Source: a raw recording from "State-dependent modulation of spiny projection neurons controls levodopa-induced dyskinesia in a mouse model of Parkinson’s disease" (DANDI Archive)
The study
The authors compare acetylcholine release from striatal cholinergic interneurons, and its control by dopamine D2 receptors, in unlesioned mice, mice with a one-sided 6-OHDA dopamine lesion, and lesioned mice made dyskinetic with repeated levodopa.

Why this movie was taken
It is one of many recordings made for that comparison, not chosen for what it shows. Acute sagittal slice of dorsolateral striatum from a male wild-type lesioned, levodopa-treated mouse, 24-48 h after the last dose (off-state). Two-photon imaging of GRAB-ACh3.0, which brightens with extracellular acetylcholine. Four columns are separate trials at one site, aligned on the stimulus; left to right: no drug, 50 nM dopamine, 10 µM quinpirole (D2 agonist), 10 µM sulpiride (D2 antagonist). Columns 2-4 were filmed 8, 24 and 37 min after column 1; washout is not stated. Top: smoothed fluorescence. Bottom: more heavily smoothed dF/F, -10% (black) to +64% (white). Twenty 1 ms pulses at 20 Hz, 2.9-3.9 s, from an electrode about 200 µm away, out of view. 45 frames, about 0.2 s each, 0-8.784 s; 0.173 µm per displayed pixel. Line scanning can make a straight band in the first frame after the stimulus. The field can shift between trials; motion, bleaching and detector background are uncorrected.

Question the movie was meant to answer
Does sensor fluorescence change around the stimulus, when and where, and does this differ between bath conditions?

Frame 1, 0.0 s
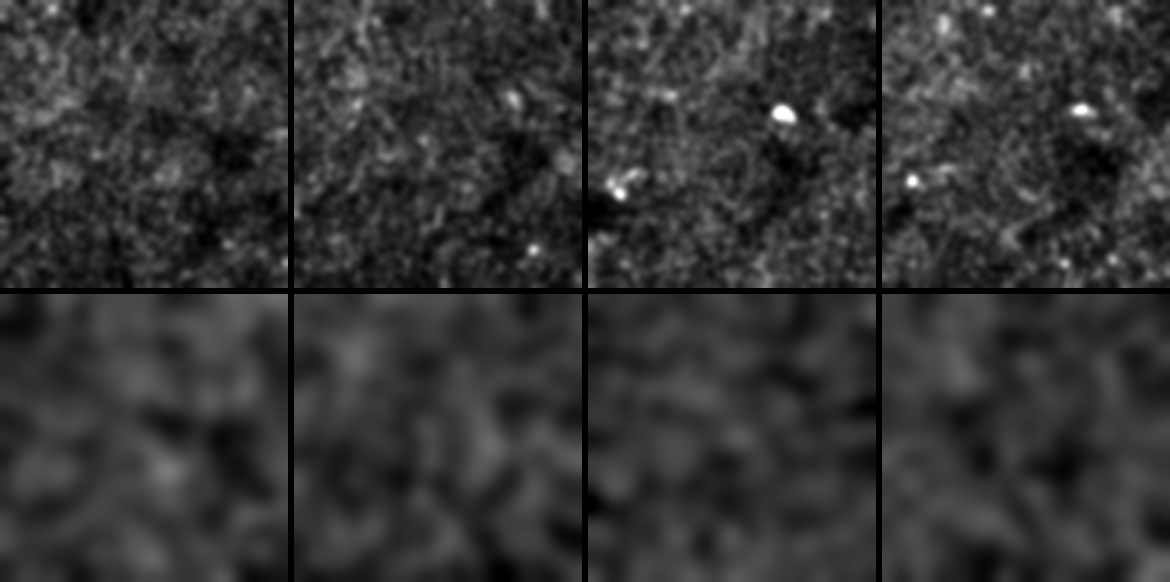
This is a patch of dorsolateral striatal neuropil about 50 µm wide, where cholinergic interneurons, only a few percent of striatal neurons, spread very dense axons among spiny projection neurons. In other slice work these interneurons fire spontaneously, and acetylcholinesterase quickly clears what they release. Dopamine acting on their D2 receptors can restrain both firing and axonal release, although in dyskinetic mice off levodopa D2 agonists did not change their firing (PMC12187130), so here the axons are the likelier site. Muscarinic autoreceptors add a second brake. The 6-OHDA lesion has removed most dopamine input and levodopa has been given repeatedly, so the trials ask whether D2 receptors still work: dopamine and quinpirole should curb evoked release, while sulpiride should lift any remaining D2 tone. The pulse train may recruit cholinergic axons directly as well as other fibres.

The tissue is now at rest, 2.9 s before the train. GRAB-ACh3.0 gives a fine-grained membrane signal across the neuropil, interrupted by darker areas that are probably unlabelled cell bodies, processes or vessels. In all four conditions dF/F is low and mottled, with no organised release site. The compact bright spots in the quinpirole and sulpiride trials, and a fainter one in dopamine, have no matching dF/F hotspot, so they are probably sensor aggregates or autofluorescent material, perhaps in a slightly shifted field. Because dF/F is relative to baseline, it cannot show whether tonic acetylcholine differs between drugs.

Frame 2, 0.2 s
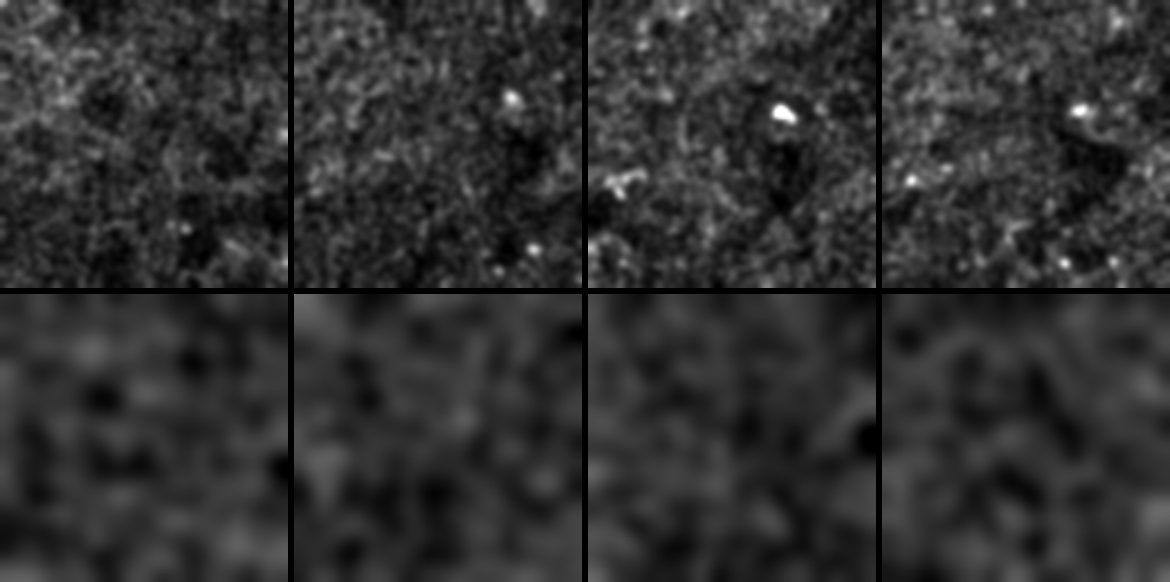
The neuropil is still at rest in all four conditions, and no acetylcholine release can be identified. The faint patches of dF/F have rearranged within 0.2 s without growing, spreading or staying at one site, as expected from photon noise on a dim sensor. Small spontaneous release events could be hidden in that flicker; in other slices, cholinergic interneurons fire asynchronously at a few spikes per second, which would give a low, diffuse acetylcholine level rather than a visible transient.

Under the flicker, the whole field has dimmed by 1 to 2% in every trial. A fall shared by all bath conditions is more likely early bleaching or settling of the sensor under the laser than a drop in tonic acetylcholine.

The compact bright spots keep their place and still lack a matching dF/F rise, which supports stable sensor accumulations or autofluorescence over active release sites. The dark area beside the largest spot also persists, consistent with a structure that lacks sensor. This quiet period sets the noise level that any evoked response must exceed; it says nothing yet about D2 control.

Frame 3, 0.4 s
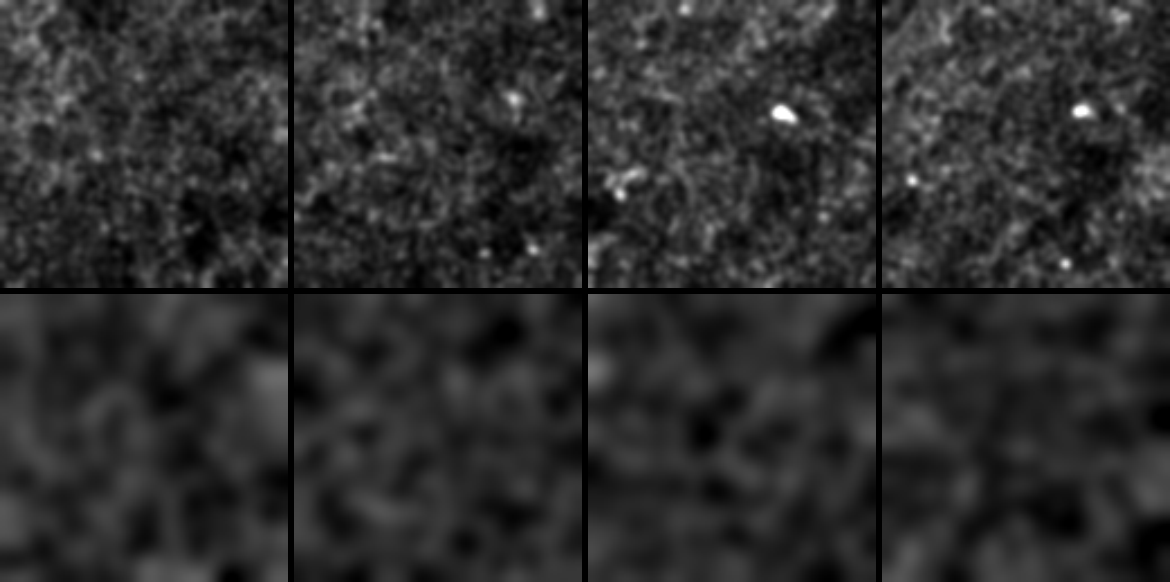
The striatal neuropil remains at rest in all four conditions, about 2.5 s before the train, with no acetylcholine release that stands out from the noise. Faint dF/F patches have appeared at the field's edge without drug and, somewhat more strongly, under quinpirole. A brief spontaneous discharge of nearby cholinergic axons could produce either, but both lie at the border, where smoothing exaggerates noise. Recurrence at the same place would strengthen the case for release.

The compact bright spots stay fixed without a dF/F rise, as before. The whole field keeps dimming in every trial, by 2 to 4% since the start, as expected of early bleaching and not of a drug effect. No drug-dependent difference is visible, and none could be attributed to D2 control of evoked release before stimulation.

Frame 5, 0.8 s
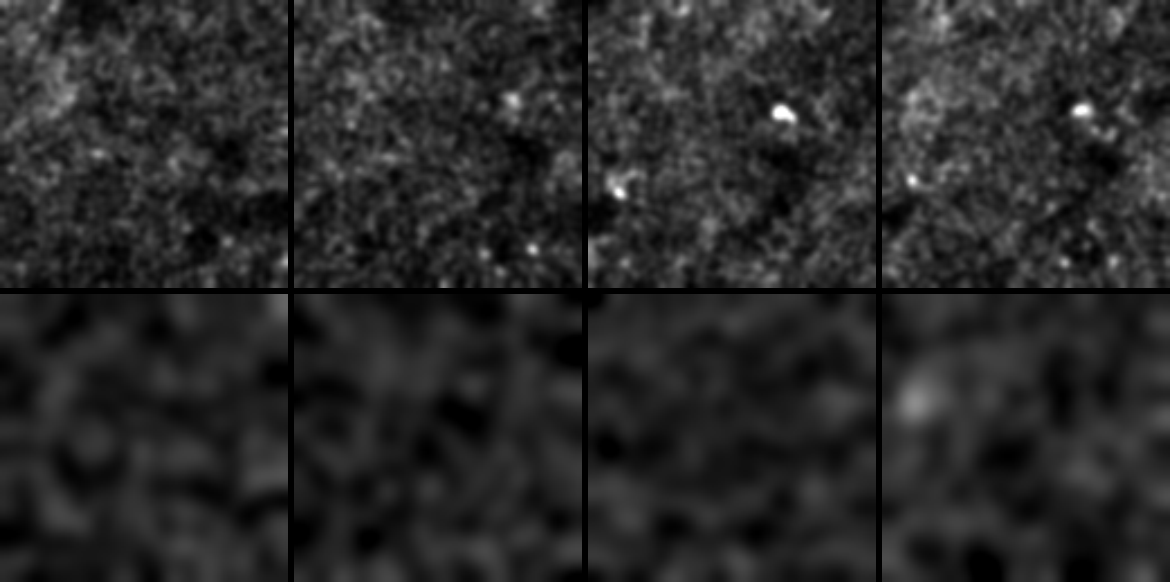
The neuropil is still at rest about 2.1 s before the train, but the sulpiride trial now has a strong candidate for spontaneous release. A patch of dF/F roughly 7 µm across stands far above the flicker, and the sensor there is about 40% brighter than its resting level, spread over the neuropil texture and away from the largest bright spot. It was absent 0.2 s earlier. A brief discharge from a cluster of cholinergic varicosities could produce this, with acetylcholinesterase limiting its spread. A single frame cannot exclude a brief imaging fault, so recurrence or decay at that site is the test. Blocking D2 receptors could in principle favour such release, but one patch in one trial cannot show that.

The no-drug edge patch from 0.4 s did not persist. A dark area lies beside a bright spot in the dopamine, quinpirole and sulpiride trials, which strengthens the reading of one unlabelled structure seen in slightly shifted fields. Slow dimming of the whole field continues in the no-drug and dopamine trials.

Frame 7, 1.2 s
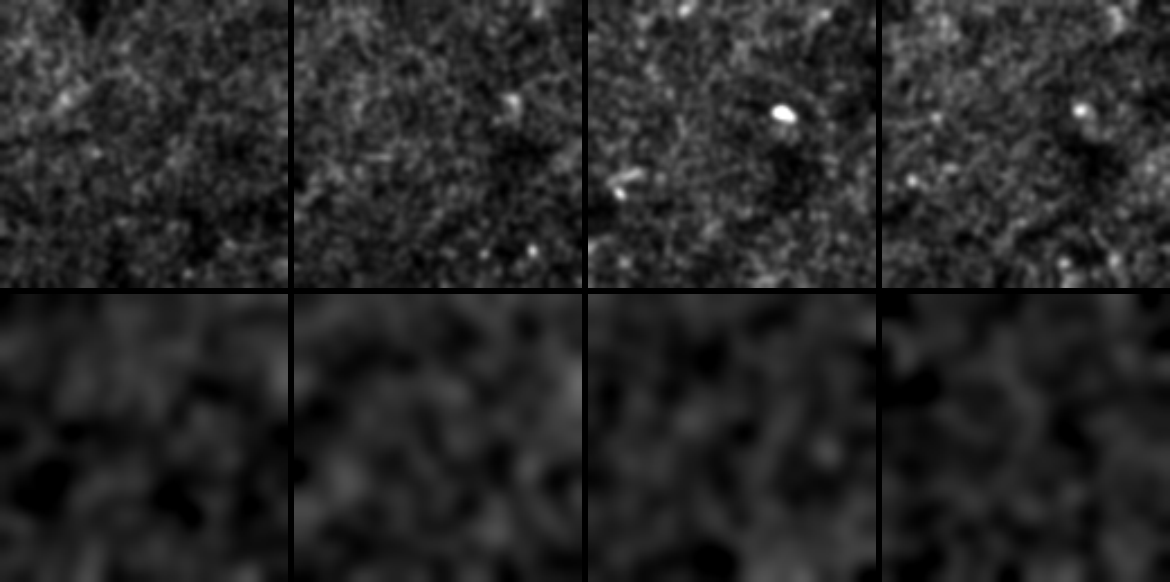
The neuropil is quiet again about 1.7 s before the train, and the candidate acetylcholine release in the sulpiride trial has faded. At 1.0 s its site kept about a quarter of the extra sensor fluorescence, and by 1.2 s it is at or below its surroundings. Such a rapid loss does not rule release out: in a single-pulse recording from another dyskinetic mouse in this dataset, the evoked sensor signal also lost about three quarters within one frame, as acetylcholinesterase cleared the transmitter and the sensor unbound. A local spontaneous release therefore remains plausible, though one event cannot establish it. A smaller, weaker patch in the no-drug trial at 1.0 s is also gone and is harder to tell from noise.

One event gives no measure of disinhibited release under D2 blockade. The shared dimming of the field has largely levelled off, leaving a steadier baseline. The dark area beside the bright spot persists in the three drug trials, still consistent with an unlabelled structure.

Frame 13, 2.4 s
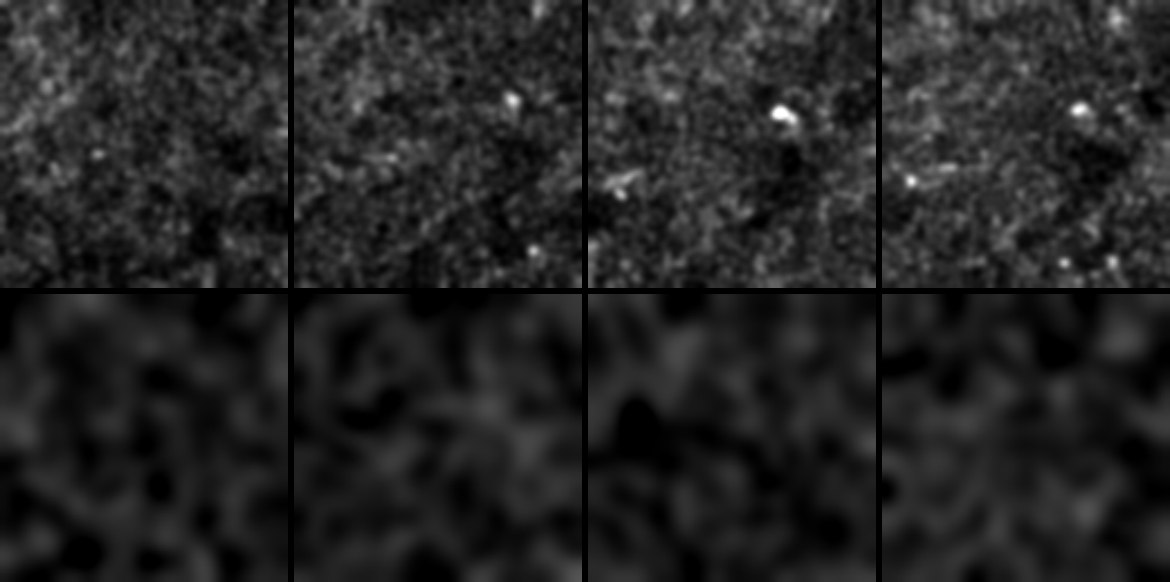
The striatal neuropil stays at rest through 2.4 s, about half a second before the train, and the cholinergic axons show no synchronised release in any bath condition. In the no-drug trial, a faint dF/F band near mid-field at 1.6 s partly overlaps a patch at 1.8 s. It is lost in the flicker by 2.0 s and never clearly exceeds the fluctuations elsewhere, so it is not convincing as acetylcholine release. The sulpiride trial also shows no recurring site, so D2 blockade is not producing visible bursts here, although a steady rise in acetylcholine would be hidden in the dF/F baseline.

The bright spot and neighbouring dark area remain in the three drug trials but are not evident in the no-drug trial. The latter probably samples a slightly different position or depth, so later differences between it and the drug trials could partly reflect different tissue rather than D2 signalling.

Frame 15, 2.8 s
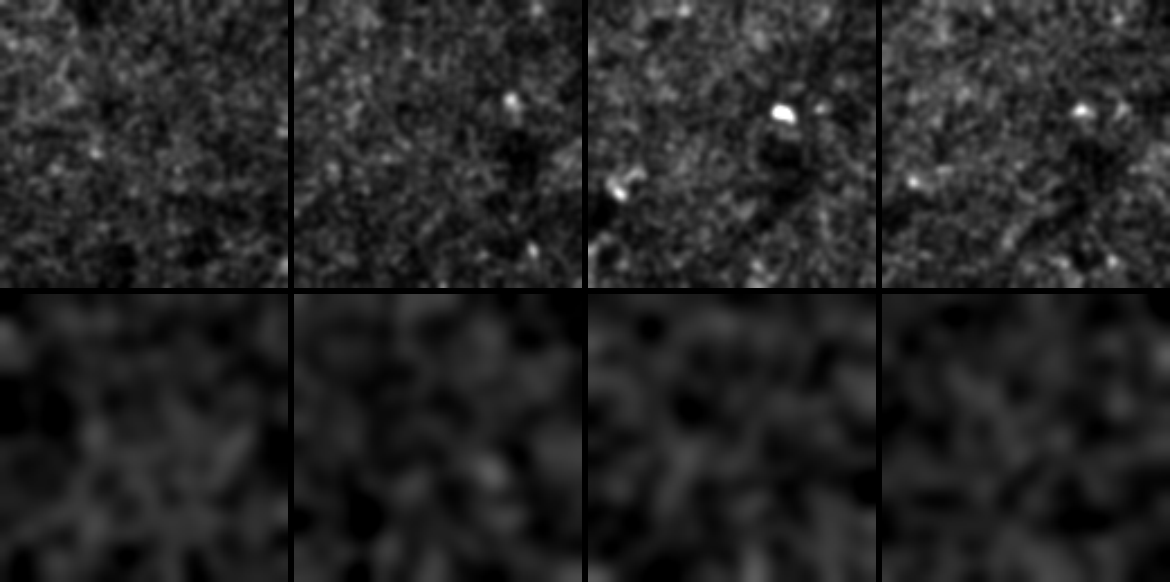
The cholinergic axons still show no synchronised release in any bath condition at 2.8 s, the last frame labelled before the train. In the dopamine trial, a dF/F patch about 4 µm across has appeared near the dark area. The sensor signal shows no clear brightening there, and the patches of 2.6 s lay elsewhere. Where baseline is dim, a few extra photons give a large fractional change, so this is probably noise.

In the no-drug trial, the lower part of the neuropil has a broader but very faint dF/F rise. This could be chance flicker, or the first acetylcholine release if the line scan overlapped the train's onset. It is within the range of earlier fluctuations, and only a strong, lasting rise in the next frames would favour release.

The tissue thus enters stimulation from a similarly low dF/F in all trials, though tonic acetylcholine and D2 tone may still differ between them.

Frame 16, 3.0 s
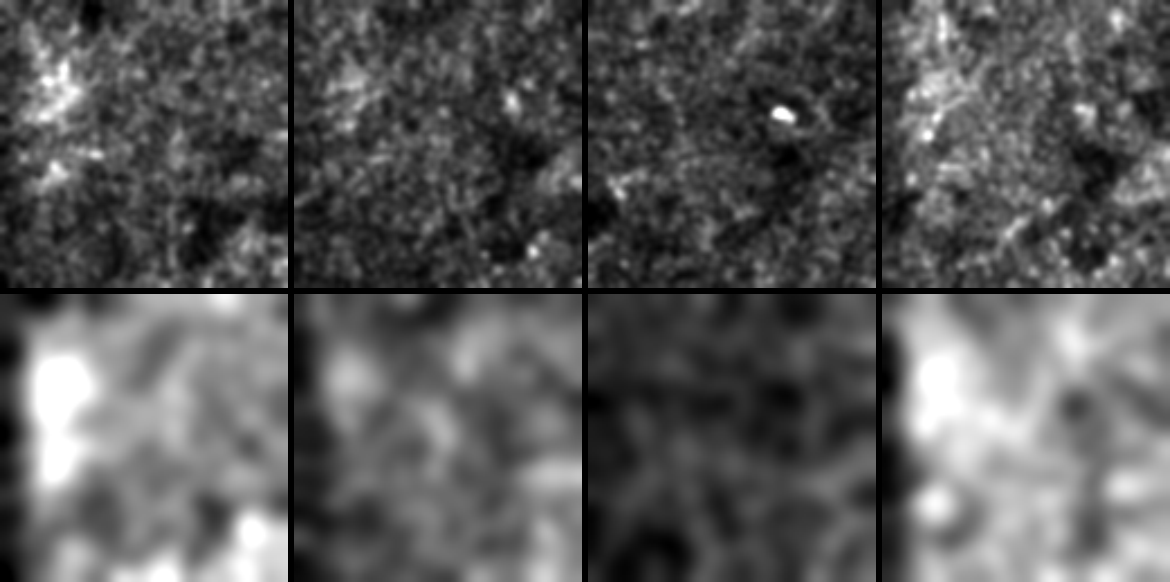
Cholinergic axons release acetylcholine across the neuropil as the train begins, and D2 signalling appears able to restrain it. Mean GRAB-ACh3.0 dF/F jumps to about 32% without drug and 36% under sulpiride, but only 19% in dopamine and 5% in quinpirole. The unchanged strip at one edge was scanned before the stimulus took effect, so position across the field also gives time. In the strips scanned within roughly 50 ms of onset, before a second pulse could add much, no-drug and sulpiride neuropil has already risen by over 40%, dopamine by about 20% and quinpirole by only a few percent; under quinpirole the rise then builds toward the last-scanned edge. This fits D2 receptors lowering the chance that the first action potential releases transmitter, by reducing calcium entry, and suggests they still work after lesion and levodopa. Sulpiride adds little visible increase, consistent with low D2 tone, although clipping hides the strongest peaks and trial order was not balanced.

Beyond the strip, a hotspot occupies a similar place in the no-drug and sulpiride trials, weaker in dopamine, suggesting largely shared tissue and perhaps denser varicosities. It also includes the site of the 0.8 s sulpiride patch. The compact spot in sulpiride coincides with a dF/F gap, supporting an inert aggregate or autofluorescence.

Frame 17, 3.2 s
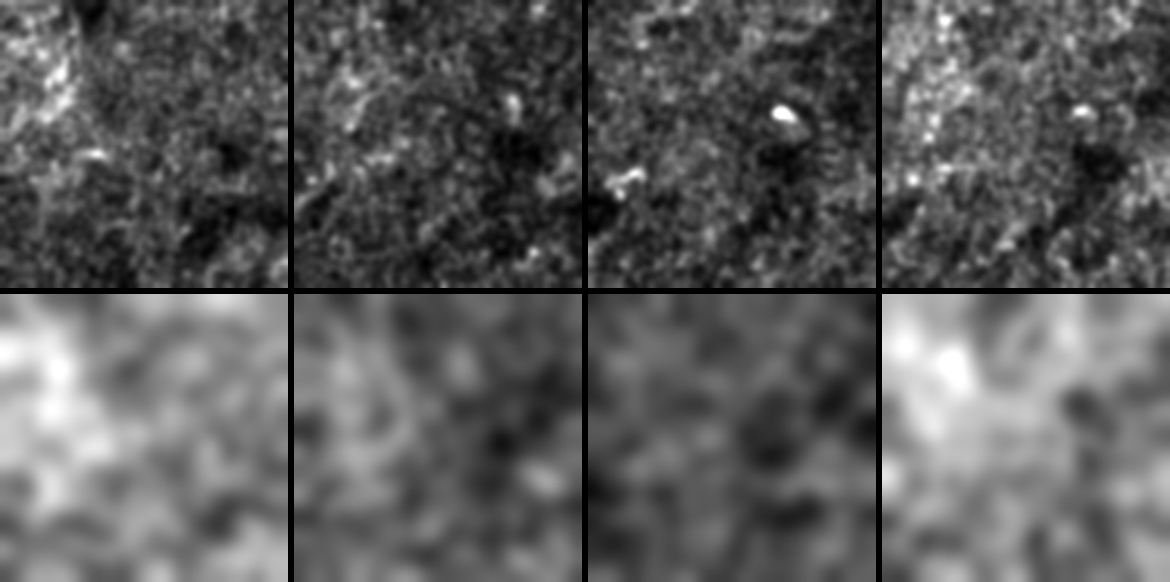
Acetylcholine release has stopped climbing although the train is still running. In the no-drug trial the clipped core of the hotspot has shrunk and the more distant neuropil is slightly lower, while sulpiride also stays high, with a smaller peak. Early-scanned tissue without drug, which had seen about one pulse at 3.0 s, is hardly brighter now after several more. This suggests that the first pulses released most of the acetylcholine. Terminal depression, muscarinic autoreceptors and acetylcholinesterase could all hold the signal at this plateau. The edge strip has now brightened in the no-drug and sulpiride trials, supporting its reading as tissue scanned before release.

Quinpirole-treated neuropil has risen broadly to about 13%, closer to the 17% in dopamine, which has not grown. Strong D2 activation therefore seems to suppress the first release most and to let it build over later pulses, as expected when release probability is low, without abolishing it. The order of the trials persists, with no drug and sulpiride near 33%. In the dopamine and quinpirole trials, the dark area stays low in dF/F, as expected of an unlabelled structure.

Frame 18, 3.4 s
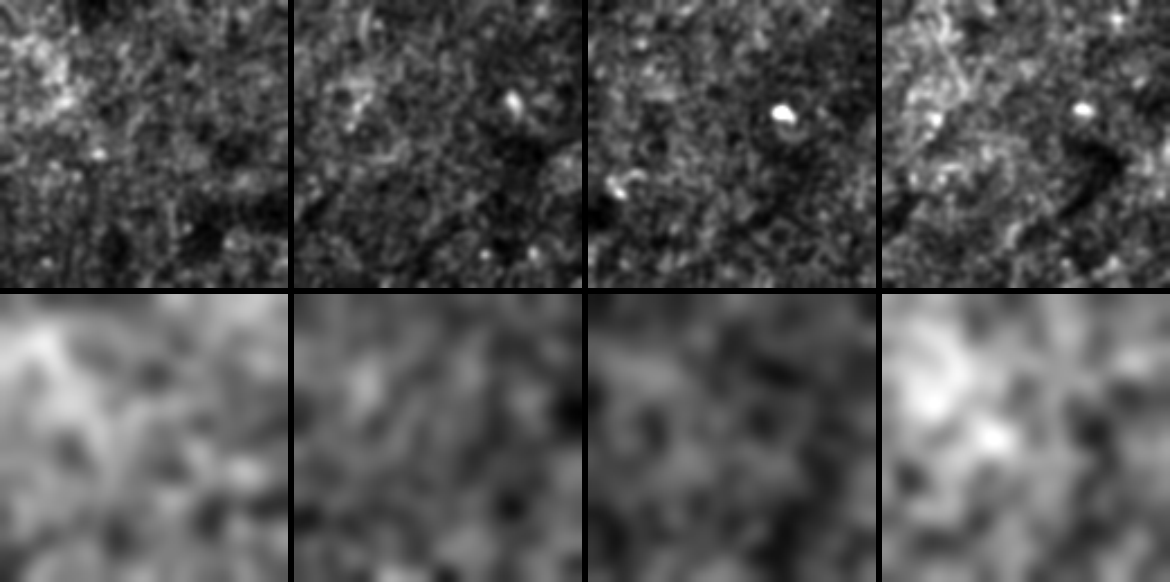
Acetylcholine release is now in a plateau that is slowly falling at a similar overall rate without drug and under sulpiride, about halfway through the train. Mean dF/F is near 28 to 29% in both. Only the hotspot is better held under sulpiride; the neuropil away from it has fallen at least as much as without drug. The later pulses probably add only enough acetylcholine to offset part of its clearance. Residual D2 restraint lifted by sulpiride could explain the better-held hotspot, but a selective effect at one site fits a small field shift or trial-to-trial variation at least as well.

Under sulpiride a second peak stands out beside the hotspot, where the sensor signal also brightens. The same place responded strongly at 3.0 s, so it may be a cluster of responsive varicosities, though its return after one weaker frame could be noise.

Neuropil in dopamine and quinpirole remains low, near 14% and 10%, and both now fall. Quinpirole's build-up therefore does not catch up with no drug: D2 activation reduces total output as well as slowing its start. Even quinpirole keeps slightly more signal at the hotspot's position than elsewhere.

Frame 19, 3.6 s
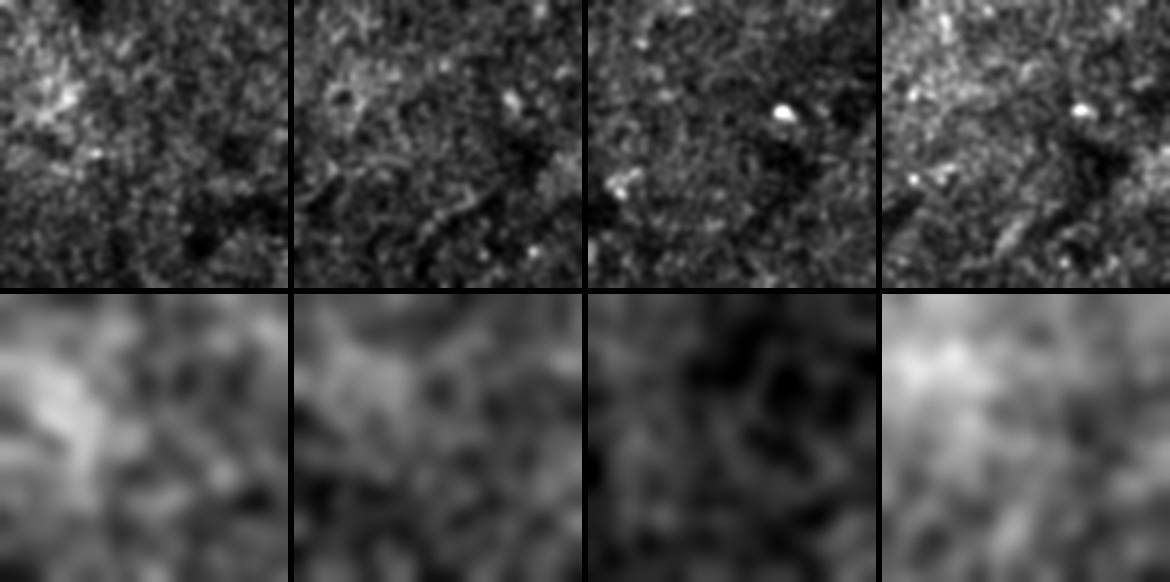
Cholinergic axons no longer release enough acetylcholine to hold the plateau, although the train still has about 0.3 s to run. Mean dF/F has fallen to about 20% without drug and 24% under sulpiride, leaving the shared hotspot as the strongest remnant. Clearance now outpaces release, probably because terminals are depressed and muscarinic autoreceptors are engaged. Sulpiride is somewhat higher, both in the hotspot and around it, but its signal has weakened too, so one frame is little evidence for better-sustained release under D2 blockade. Its second peak has fallen back toward the plateau; that could be noise or brief release, since this sensor can lose most of a single-pulse response within one frame.

Quinpirole-treated neuropil has dropped close to rest except around the hotspot's position, while the dopamine trial keeps a weak, broad rise of about 11%. Stronger D2 activation by 10 µM quinpirole than by 50 nM dopamine would fit the lower quinpirole response seen since the train began, though slightly different tissue depth could contribute.

